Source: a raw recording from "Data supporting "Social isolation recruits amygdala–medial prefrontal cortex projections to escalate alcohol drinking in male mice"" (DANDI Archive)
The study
The authors ask how social isolation and the pathway from the basolateral amygdala to the medial prefrontal cortex affect alcohol drinking, and neural responses to alcohol and social contact, in male mice. Neurons are imaged with a head-mounted miniscope through an implanted GRIN lens, before or during isolation.

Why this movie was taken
It is one trial (14 of 30) from one of many cued drinking sessions, not chosen for what it shows. Mouse Cohort13b-M2-2, during social isolation, moves freely; 15% alcohol and water bottles are both offered, without optogenetic stimulation. One-photon imaging of prelimbic cortex; GCaMP7f brightens when a neuron is active. Left: background-filtered fluorescence. Right: each pixel minus its 25th percentile in this clip, a difference and not dF/F. The clip runs 0 to 59.7 s in 200 frames, about 0.3 s apart, each averaging 3 raw frames. Cue light at 9.8 s, signalling about a minute of access; water licks at 14.8-15.3 s (3), 19.9 s and 25.8 s; no alcohol licks recorded. The mouse is not shown. Contrast is fixed within the movie; motion and bleaching are uncorrected; scale not recorded; the view may be rotated or mirrored.

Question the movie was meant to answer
Does activity of prelimbic neurons change around the cue, bottle access or licks, and if so in which cells and when?

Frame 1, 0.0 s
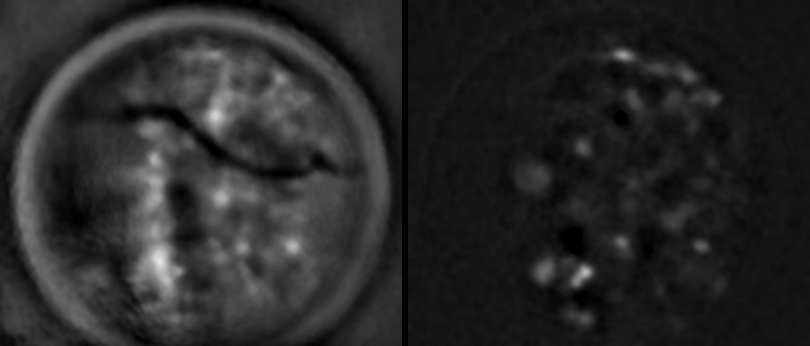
Prelimbic cortex, part of the medial prefrontal cortex, is seen through the round face of a GRIN lens. Its neurons combine inputs, including those from the basolateral amygdala, with information about cues, choices and outcomes. When a neuron fires, calcium enters through voltage-gated channels and binds GCaMP7f. The signal rises quickly and fades over roughly a second or more, so it reports bursts better than single spikes. A blood vessel crosses the tissue as a dark, winding line because haemoglobin absorbs light. The trial asks whether these cells change around the cue, bottle access or water licks in this isolated mouse.

The cue is still almost ten seconds away, yet the network is already active. In the difference view, scattered soma-sized spots on both sides of the vessel stand above their own low level, strongest in a small cluster near one edge of the field. This is probably ongoing activity related to movement, arousal or expectation, though the unseen behaviour leaves that open. A broader, dimmer patch is probably an out-of-focus cell. Dark spots mark places below their usual low level, perhaps quieter cells or filtering around active neighbours. The string of signal along the lens rim could partly be tissue motion. A single frame cannot separate rising from decaying transients.

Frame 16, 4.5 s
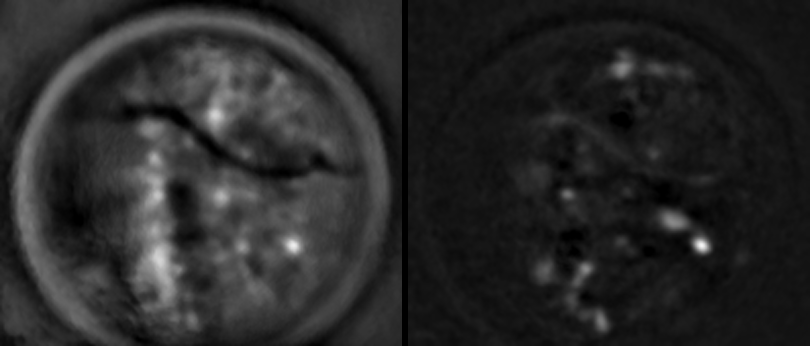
Activity is passing from one set of prelimbic neurons to another, still more than five seconds before the cue, so this turnover cannot be a response to it. Two neighbouring cells on the far side of the field from the early cluster lead the change: the broader one brightens from about 1.5 s, the compact one sharply by 2.4 s, and both remain high at 4.5 s. GCaMP7f would fade after one brief burst, so they are probably firing repeatedly. Shared input could drive both, though scattered light may also couple neighbours. A smaller cell joins at about 2.4 s and dims slightly by 4.5 s, while a cell near the upper rim climbs strongly between 1.8 and 3.6 s.

Meanwhile the early cluster and the broad patch dim over seconds, suggesting their firing has slackened. From 3.0 s the vessel's outline appears in the difference view, probably from a slight tissue shift, so faint changes along edges are less certain than the steady pair. A new spot near the bottom rim, however, climbs from 3.9 s without a matching jump of the vessel, so it is probably another neuron switching on.

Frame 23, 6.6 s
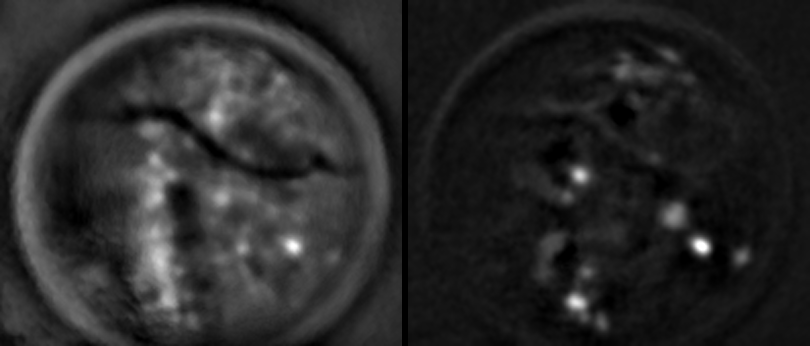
More prelimbic neurons are joining in while the earlier pair stays active, and with the cue still about three seconds away this recruitment remains spontaneous or tied to unseen behaviour. The cells rise at different speeds, which argues against one shared pulse. A cell near the rim, beyond the compact bright one, strengthens gradually from 4.8 s, as does another toward the bottom rim, consistent with calcium building up over repeated spikes. A third, below the vessel on the opposite side from the pair, appears between 5.4 and 6.0 s and keeps brightening, more like a burst.

The compact cell does not merely hold its level: its calcium signal climbs by about 40% between 4.5 and 6.0 s, though the difference view is near its display ceiling and hides much of this. That second climb means it is firing again or faster. Its broader neighbour changes from elongated to rounder, perhaps because two overlapping cells are trading activity, though a tissue or focus shift could do this too. By 6.6 s the vessel and lens rim show in the difference view and the upper string breaks into streaks, so movement probably explains those edges better than firing.

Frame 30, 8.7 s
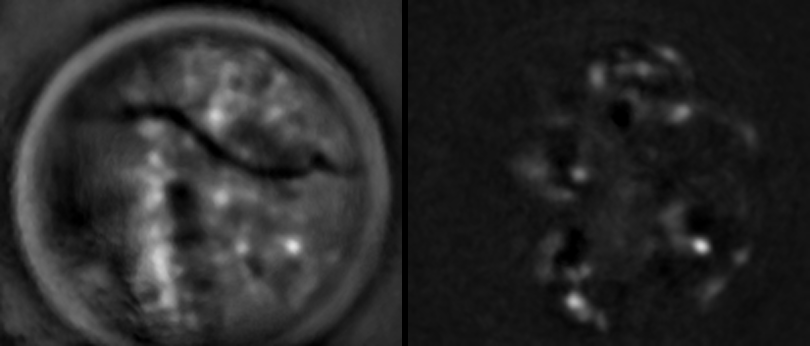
The cells recruited earlier are winding down while a different set switches on, still about a second before the cue, so this handover cannot be a response to the light. The burst-like cell opposite the pair loses half its signal between 6.6 and 8.7 s, and the pair's broader member falls by a similar share over the same time. Declines over about two seconds fit calcium clearing as firing slackens. The compact cell loses about a third, more than its saturated display suggests; its slower fall may mean some spikes continue, but it is no longer being driven as before. A small cell near it rises by 7.2 s and is nearly gone by 8.1 s, as a brief burst would look.

Across the vessel, two compact spots brighten between 8.1 and 8.7 s, probably newly active neurons, while a diffuse patch on the opposite flank grows, perhaps an out-of-focus cell. The vessel and rim outlines fade, suggesting the tissue is settling back, so some of these changes, particularly the elongated signal near the rim and the bent shape beside the compact cell, may include movement.

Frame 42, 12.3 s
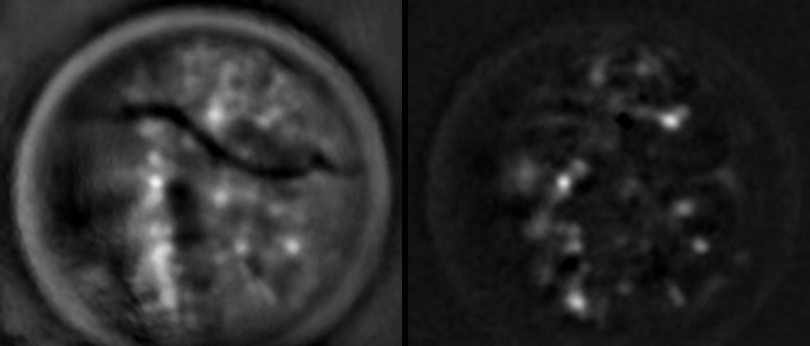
The prelimbic network shows no field-wide surge when the cue comes on at 9.8 s, but it goes through a burst of recruitment soon afterwards. In the 1.5 s from about 10.5 s, roughly seven to twelve sites begin to rise, depending on how strict the criterion is, against at most three to five in any 1.5 s before the cue. First, an active patch across the vessel gains a second lobe from about 10.8 s and keeps strengthening, as if an adjacent cell joins in. Beside a spot that was already active, a neighbouring cell starts by 11.4 s and climbs steeply through 12.3 s in both views, so it is probably a real burst. Weaker cells in the lower half follow from about 11.1 to 12.0 s, and another, near the long-active compact one, emerges at 12.3 s.

The compact cell fades gradually through the cue, so the network is changing members rather than simply becoming more active. The new activity precedes the first lick, so drinking cannot cause it. Onsets spread over about one to two seconds fit alerting, orienting or approach set off by the cue better than one fast sensory volley. In the prefrontal cortex of other mice, many neurons encode reward cues (PMC10328514), but one trial cannot exclude spontaneous turnover. Rim and vessel outlines return from about 10.5 s, so the fainter changes may be movement.

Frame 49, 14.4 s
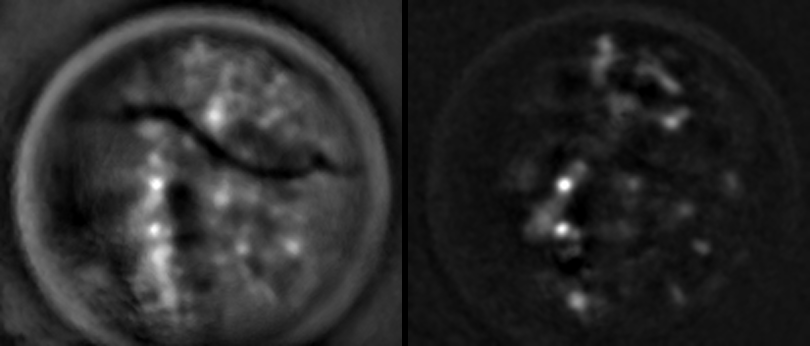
A small local group of prelimbic neurons now dominates the activity, just before the first water lick at 14.8 s. The neuron that switched on after the cue climbs further until about 13.2-13.5 s and then stays high, so it is probably still firing rather than just clearing calcium from one burst. On the same side of the vessel, a second compact cell begins to rise at about 12.3 s and ramps almost steadily through 14.4 s, as if spikes keep arriving for two seconds rather than in one sharp burst. Both also stand out in the filtered view. The diffuse patch between them strengthens to about 13.2 s, perhaps from out-of-focus cells or neuropil.

Elsewhere, the two-lobed patch across the vessel dims after about 12.9 s, and the long-active compact cell and its recently active neighbour fade. This second rise builds up toward the licks, so it could accompany approach or preparation to drink, but one trial cannot exclude spontaneous turnover. Vessel outlines weaken from 13.2 s as a diagonal streak emerges across the vessel, so a tissue shift may explain that streak.

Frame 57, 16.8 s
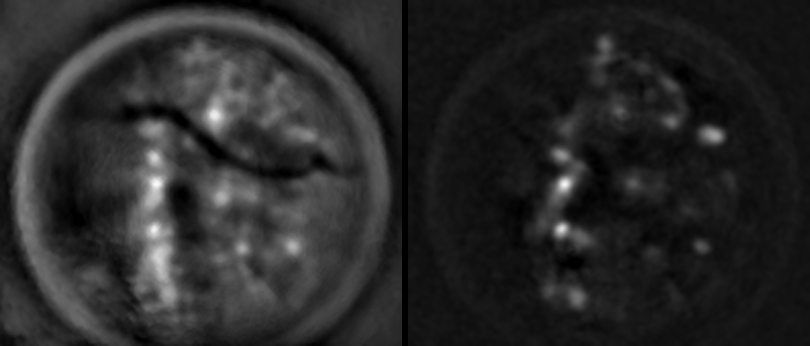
Different prelimbic neurons become active as the first water bout ends, while the pair that dominated beforehand begins to wind down. Across the vessel from that pair, near the field's edge, a cell is barely detectable at 15.3 s, half a second after the first lick, clear at 15.6 s and still brightening at 16.8 s. Beside the pair's upper member, a second cell emerges at about 15.9 s and strengthens through 16.8 s. Both also brighten in the filtered view, and their sustained rises suggest continued firing. Their onsets, about 0 to 0.6 s after the last lick, could reflect licking itself, water's sensory consequences, outcome evaluation or the next movement; in rats, licking during consumption modulates many prelimbic neurons (PMC3622888). One trial cannot exclude spontaneous turnover.

The pair's lower member is highest at 14.7-15.0 s, drops by about a quarter by 15.9 s and then levels off, whereas the upper one holds until about 16.5 s, so their firing slackens at different times. Activity that builds before the licks and peaks around them fits approach or preparation better than a response to water. Vessel edges and streaks sharpen briefly at 15.3 s, perhaps from movement, but the new compact cells outlast them.

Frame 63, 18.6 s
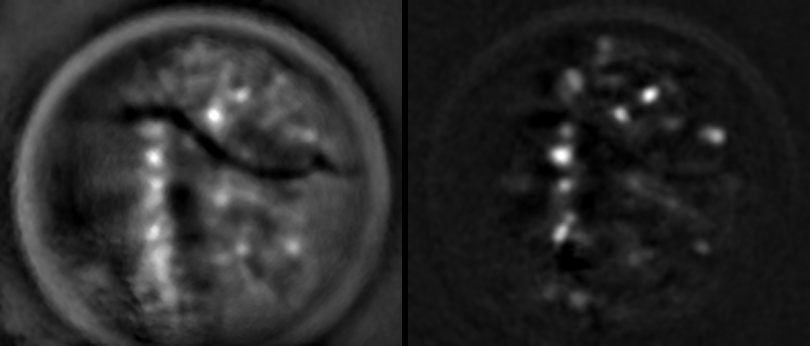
Prelimbic activity shifts again in the gap between water licks, as two neighbouring neurons across the vessel from the earlier pair switch on. One is barely detectable at 16.8 s, emerges by 17.1 s and is still climbing at 18.6 s; the other rises more gently over the same period. Both strengthen in the filtered view, and their ramps of over a second suggest repeated firing. They begin about 1.5 s after the last lick and three seconds before the next, so they are unlikely to be a direct lick response. Renewed approach, a pause at the spout or spontaneous turnover all remain possible.

The edge cell keeps building after the bout, adding about a third to its signal between 16.8 and 17.7-18.0 s, and only then falls by about a fifth, so its firing outlasted the three licks by more than two seconds. The cell that joined beside the pair's upper member keeps brightening to about 18.0-18.3 s, then levels off, while that upper member fades steadily and the lower one fades later and less. A diffuse patch rising from 17.4 s is probably out of focus, but vessel outlines reappear by 18.6 s, so movement may contribute.

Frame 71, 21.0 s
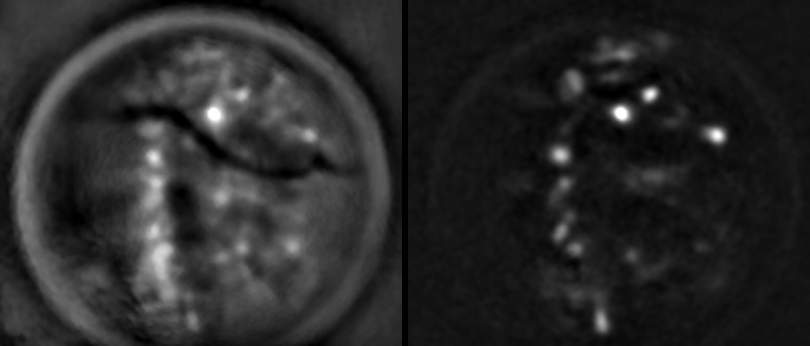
One prelimbic neuron now brightens around a second drinking event: the cell near the field's edge that rose after the first water bout. It had been fading through 19.8 s, then rises again at about 20.1 s, just after the single lick at 19.9 s, and has nearly doubled by 21.0 s. Two rises after water make a response to water contact, or to the movement around it, more plausible, but two occasions cannot rule out coincidence.

The newly active pair on the same side of the vessel splits. One member climbs from before the lick through 21.0 s, probably by continued firing, while its partner loses about a fifth after 19.8 s. The bright cell across the vessel fades from 18.9 s, and a small neuron below it appears by 19.5 s, before the lick. A signal near the bottom rim is faint at 19.8 s and strong by 20.7 s. The same site lit up before the cue, at 4.2-4.8 s, so it is probably a neuron firing again rather than a moving edge, despite its elongated shape and the fresh streaks near the opposite rim.

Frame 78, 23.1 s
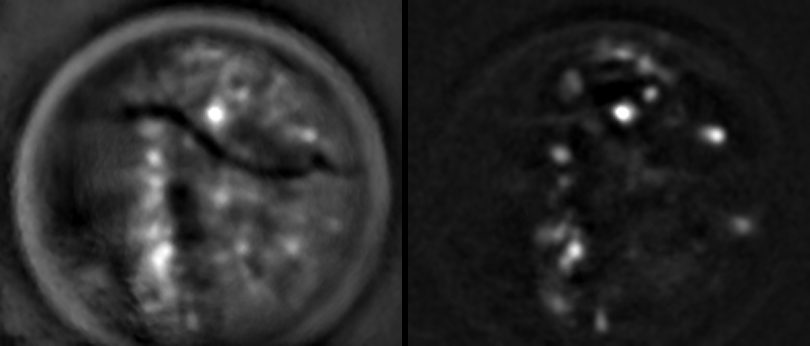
Prelimbic activity turns over again between water licks, with a local group across the vessel from the brightest cell taking over. In that group, one neuron climbs from about 21.3 s through 23.1 s and also brightens in the filtered view, so it is probably firing repeatedly, while its neighbour jumps up at 21.3-21.9 s and is already fading by 22.5 s, as a short burst would. The elongated spot beside them blurs into a broader patch, perhaps from neighbouring cells or a small tissue shift. Near the opposite edge of the field, another cell is faint at 22.2 s, clear by 22.5 s and then level, also like a short burst. These rises start about 1.4 to 2.3 s after the 19.9 s lick and more than three before the next, so direct lick responses are unlikely.

The brightest cell stays high while its partner keeps dimming. The edge cell peaks at 21.6 s, about 1.7 s after the lick, and has lost roughly a quarter by 23.1 s, although the display ceiling makes it look steady. A rise that long after a single contact suggests a burst of firing lasting more than a second, followed by calcium clearing. The bottom-rim signal also fades smoothly, which fits clearing in a neuron.

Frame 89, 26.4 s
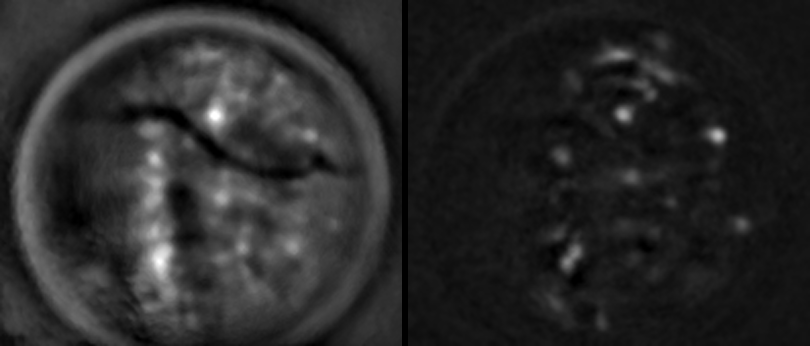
The active prelimbic ensemble is winding down rather than building toward the third water lick at 25.8 s. The brightest neuron dims from about 24.0 s, and the local group across the vessel keeps its two-lobed shape while fading. This gradual decline over seconds suggests their firing is slackening, and it begins too early for the lick to be the cause.

One exception is the small cell near the edge opposite that group: it strengthens again at about 24.0 s before fading, so it probably fired again after the short burst proposed earlier. The edge cell that brightened after the first two drinking events falls by less than half between 23.1 and 26.1 s, in the way calcium clears, and then turns upward, regaining about a fifth by 26.4 s. That timing, about 0.3 to 0.6 s after the lick, is compatible with another water-related response, but a single frame of recovery is too little to count as strong support.

A faint spot beneath the vessel at 26.4 s could be a neuron starting to fire after the lick, but arcs near the upper rim from 25.2 s suggest tissue movement.

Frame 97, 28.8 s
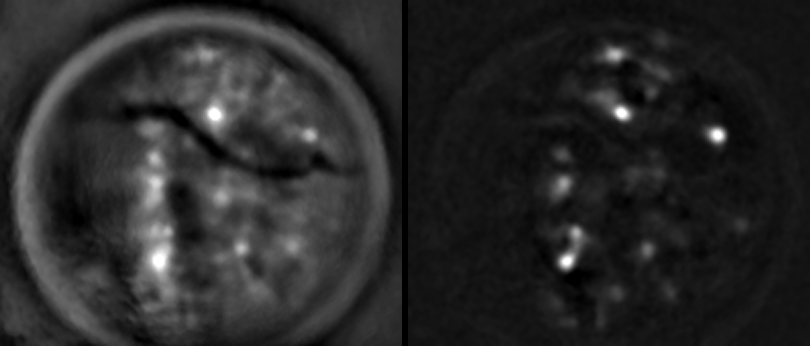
A third water lick is followed by a clear rise in the edge cell, so its small recovery at 26.4 s now looks like the start of a stronger response. It doubles from 26.1 s to a peak near 27.9 s, two seconds after the 25.8 s lick, and eases by only about a tenth by 28.8 s with no further lick recorded. Its three rises each begin within about 0.6 s of a lick and go on for one to two and a half seconds, which favours a water-related signal, perhaps licking, taste, outcome or the movement that follows. No other site rises comparably after all three, although three events keep coincidence possible.

Other prelimbic neurons join later, reversing the wind-down. The formerly brightest neuron climbs from about 27.6 s, with a diffuse neighbour appearing at its side. Across the vessel, another cell emerges from 27.3 s, the two-lobed group strengthens from 27.6 s, chiefly in its lower lobe by 28.8 s, and a small cell appears by 28.5 s. These staggered onsets suggest sequential recruitment, perhaps during leaving the spout or renewed approach. The suspected neuron beneath the vessel spreads into a weak haze, so it was probably not a new burst.

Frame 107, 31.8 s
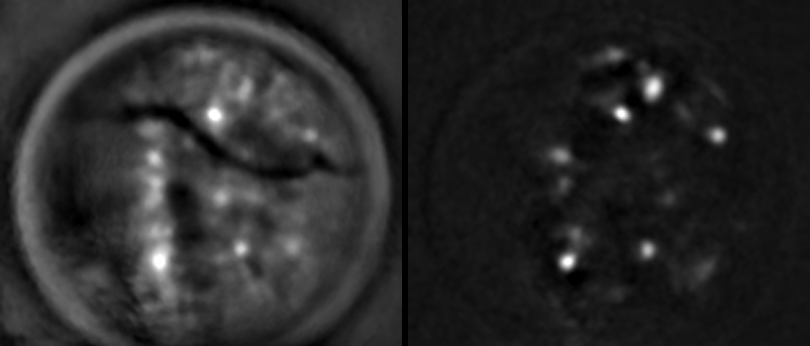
A new prelimbic neuron ramps up well after drinking has stopped, while the cell linked to water winds down. The newcomer lies beside the formerly brightest neuron, on the same side of the vessel. It is faint at 28.8 s, clear by 29.4 s and still climbing at 31.8 s, and it stands out in the filtered view too. A rise lasting over two seconds suggests sustained firing. Starting about three seconds after the last lick, it fits leaving the spout, a new action or spontaneous turnover better than a direct water response.

The edge cell fades throughout, losing about a third between 28.8 and 31.8 s, as a response would once water is no longer being sampled; the display ceiling hides the first part of this fall. Across the vessel, the small cell that appeared by 28.5 s peaks near 29.7-30.3 s, then eases. Nearby, one neuron strengthens to about 30.0 s while its neighbour dims, so these two are not simply sharing one drive. The two-lobed group's upper lobe fades more than its lower. A hazy patch from 30.9 s is probably out of focus, or tissue movement, since rim streaks accompany it.

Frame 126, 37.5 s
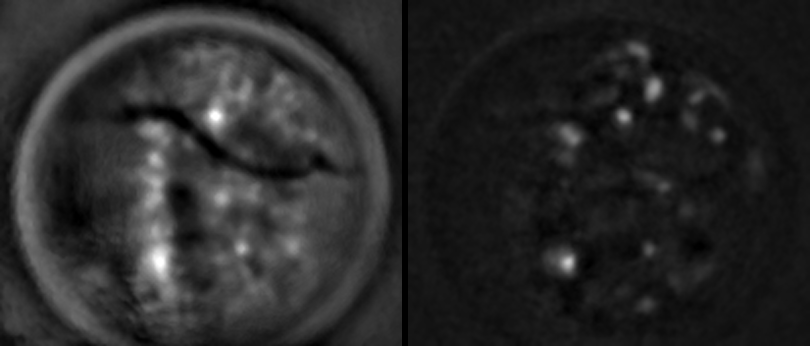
The prelimbic ensemble is mostly winding down, with no licks recorded since 25.8 s, although a few neurons still start or resume firing. The edge cell fades smoothly, losing about 60% by 37.5 s, and shows no new rise without water, so the proposed water association survives but is not proved. Across the vessel, two long-active compact neurons also dim over several seconds, probably as sustained firing slackens.

The last newcomer and its neighbour follow different courses: both dim by 33.6 s, then the larger cell brightens again from 34.2 s to about 34.8 s, while the more compact one recovers only from about 35.7 s and peaks at 36.6-36.9 s. This argues against one shared drive. Between them and the edge cell, an elongated spot rises from about 32 s to 33.6 s and then fades, perhaps a neuron's burst.

Just across the vessel, a cell climbs from about 36 s through 37.5 s, joined by a second from 36.9 s, and at 37.5 s haze appears abruptly beside the lowest bright neuron, perhaps an out-of-focus cell switching on. Vessel outlines at 33.6-34.8 s and late streaks mean tissue movement may explain some of the weaker changes.

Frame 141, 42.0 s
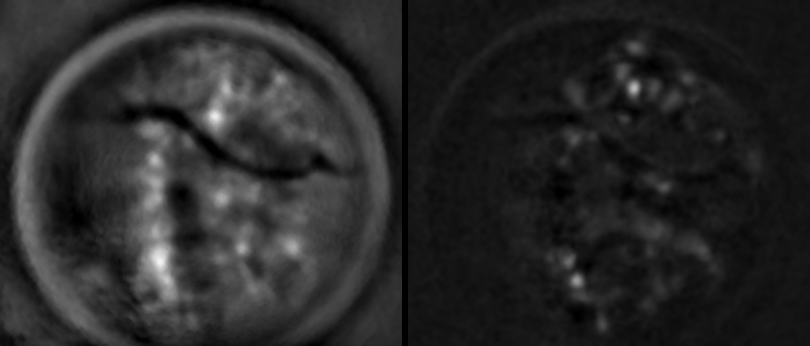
Prelimbic activity is passing to new neighbours of cells that were already active, more than 12 s after the last recorded lick, so this turnover needs no drinking to drive it. Beside the lowest bright neuron, a compact cell appears by 39.6 s, peaks near 40.5 s and then fades, as a burst followed by calcium clearing would, while the older neuron declines more slowly. Across the vessel, another neuron switches on by 40.5 s and is still bright at 42.0 s, standing out in the filtered view too, so it is probably firing repeatedly. The two longer-active cells flanking it dim, which argues against one drive shared by this local group.

Just below the vessel, a spot that strengthens at 38.4 s gains a second lobe by 39.6 s, probably an adjacent cell joining briefly, and both then weaken. The bottom-rim spot returns weakly at 41.1-41.7 s for the third time, after 4.8 and 21 s, which favours a neuron. Vessel outlines sharpen from 41.4 s, so the diffuse band at 42.0 s may reflect tissue movement.

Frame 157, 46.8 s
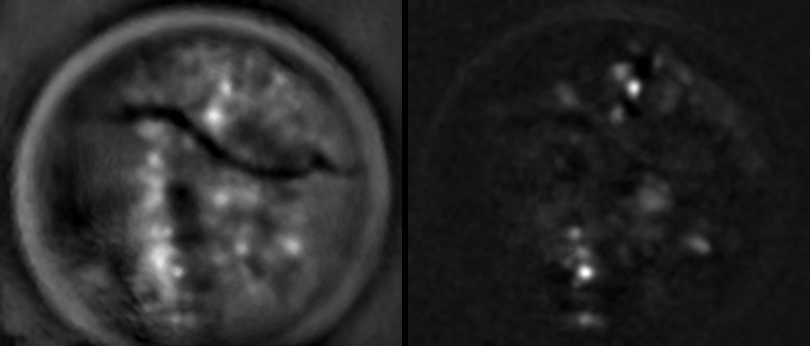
Prelimbic activity hands over between adjacent neurons about 16 to 21 s after the last recorded lick, so sampling fluid is not its direct trigger. The lowest bright neuron fades while a cell touching it emerges at 42.9-43.5 s, overtakes it by 44.4 s and stays brightest through 46.8 s. It also stands out in the filtered view, so it is probably firing repeatedly. Another cell nearby switches on by 43.5 s and persists.

Across the vessel, the local group narrows: several members dim after about 44.4 s, while one rises sharply from 45.0 s and is strongest at 46.2-46.8 s. Dark spots deepen beside it, perhaps neighbours going quiet, though filtering could contribute.

The diffuse band strengthens at 42.9 s as vessel outlines vanish, so tissue movement alone now seems less likely; out-of-focus neuropil is possible. One end resolves by 44.4-45.3 s into the compact cell that dominated before the cue. It is active again at about a third of that earlier level and eases only slightly by 46.8 s, so the same neuron takes part with and without a cue ahead of it. Strong vessel and rim outlines at 45.9 s mark a tissue shift, but the brightest cells outlast it; the hazy patch at 46.8 s is less certain.

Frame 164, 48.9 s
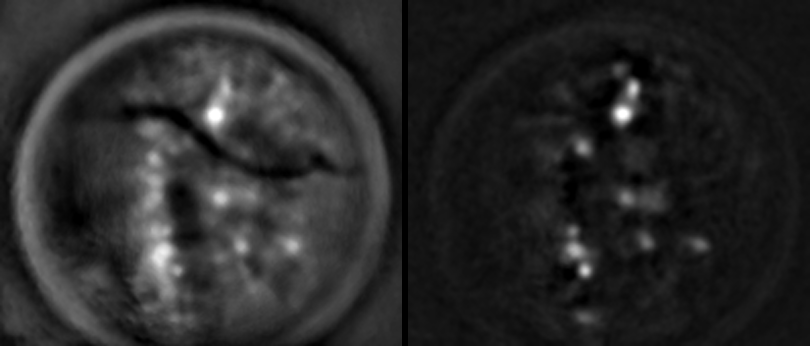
The prelimbic neuron that was brightest around the drinking events becomes the brightest again, 21 to 23 s after the last recorded lick, so it does not need drinking to fire. Lying close to the vessel, it strengthens slightly by 47.4 s, sharply by 48.0 s and further through 48.6-48.9 s, and it also brightens in the filtered view, as repeated firing would. Its neighbour, which had been leading, stays active, so their activity overlaps rather than switching cleanly.

Across the vessel, several cells emerge between 47.4 and 48.0 s: one close to the vessel, one beside the hazy patch and one farther below. The first two keep strengthening, while the third levels off. In the lowest cluster, one member brightens as the formerly brightest dims. Shared input could recruit these cells together, but vessel outlines vanish in the same interval, so a tissue shift may contribute to the simultaneous onsets. The hazy patch outlasts that change, making an out-of-focus cell or neuropil more likely than movement alone.

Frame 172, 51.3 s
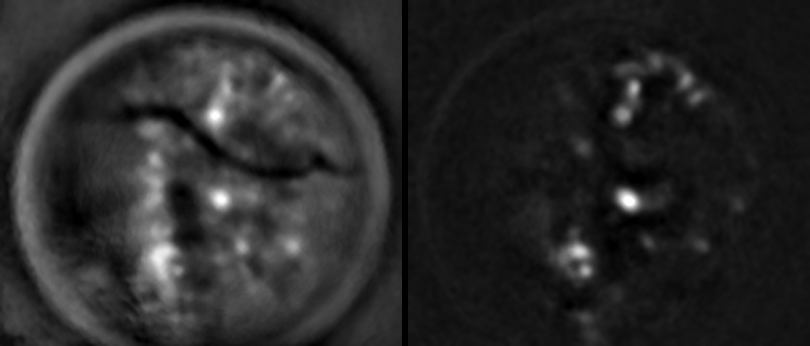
Activity passes across the vessel, more than 23 s after the last recorded lick, as the neuron beside the hazy patch takes over as the brightest. It rises between 49.2 and 49.8 s and keeps climbing through 51.3 s in both views, so it is probably firing repeatedly. The patch beside it weakens, so the two are not simply sharing one drive or scattered light.

The formerly brightest neuron drops between 49.2 and 49.8 s, then fades more slowly, while the cell touching it changes little. Vessel outlines flare at 49.8 s, so a tissue shift may exaggerate that first drop, but the decline outlasts it. The cell just across the vessel also fades steadily.

Two compact spots on the flank near the rim are faint at 49.2 s and clear by 49.8 s; by 51.0 s an arc links them to the older pair. Their persistence after the outlines fade favours neurons, though movement near the rim remains possible. The lowest cluster spreads into a ring by 51.0 s, perhaps as neighbouring cells join in.

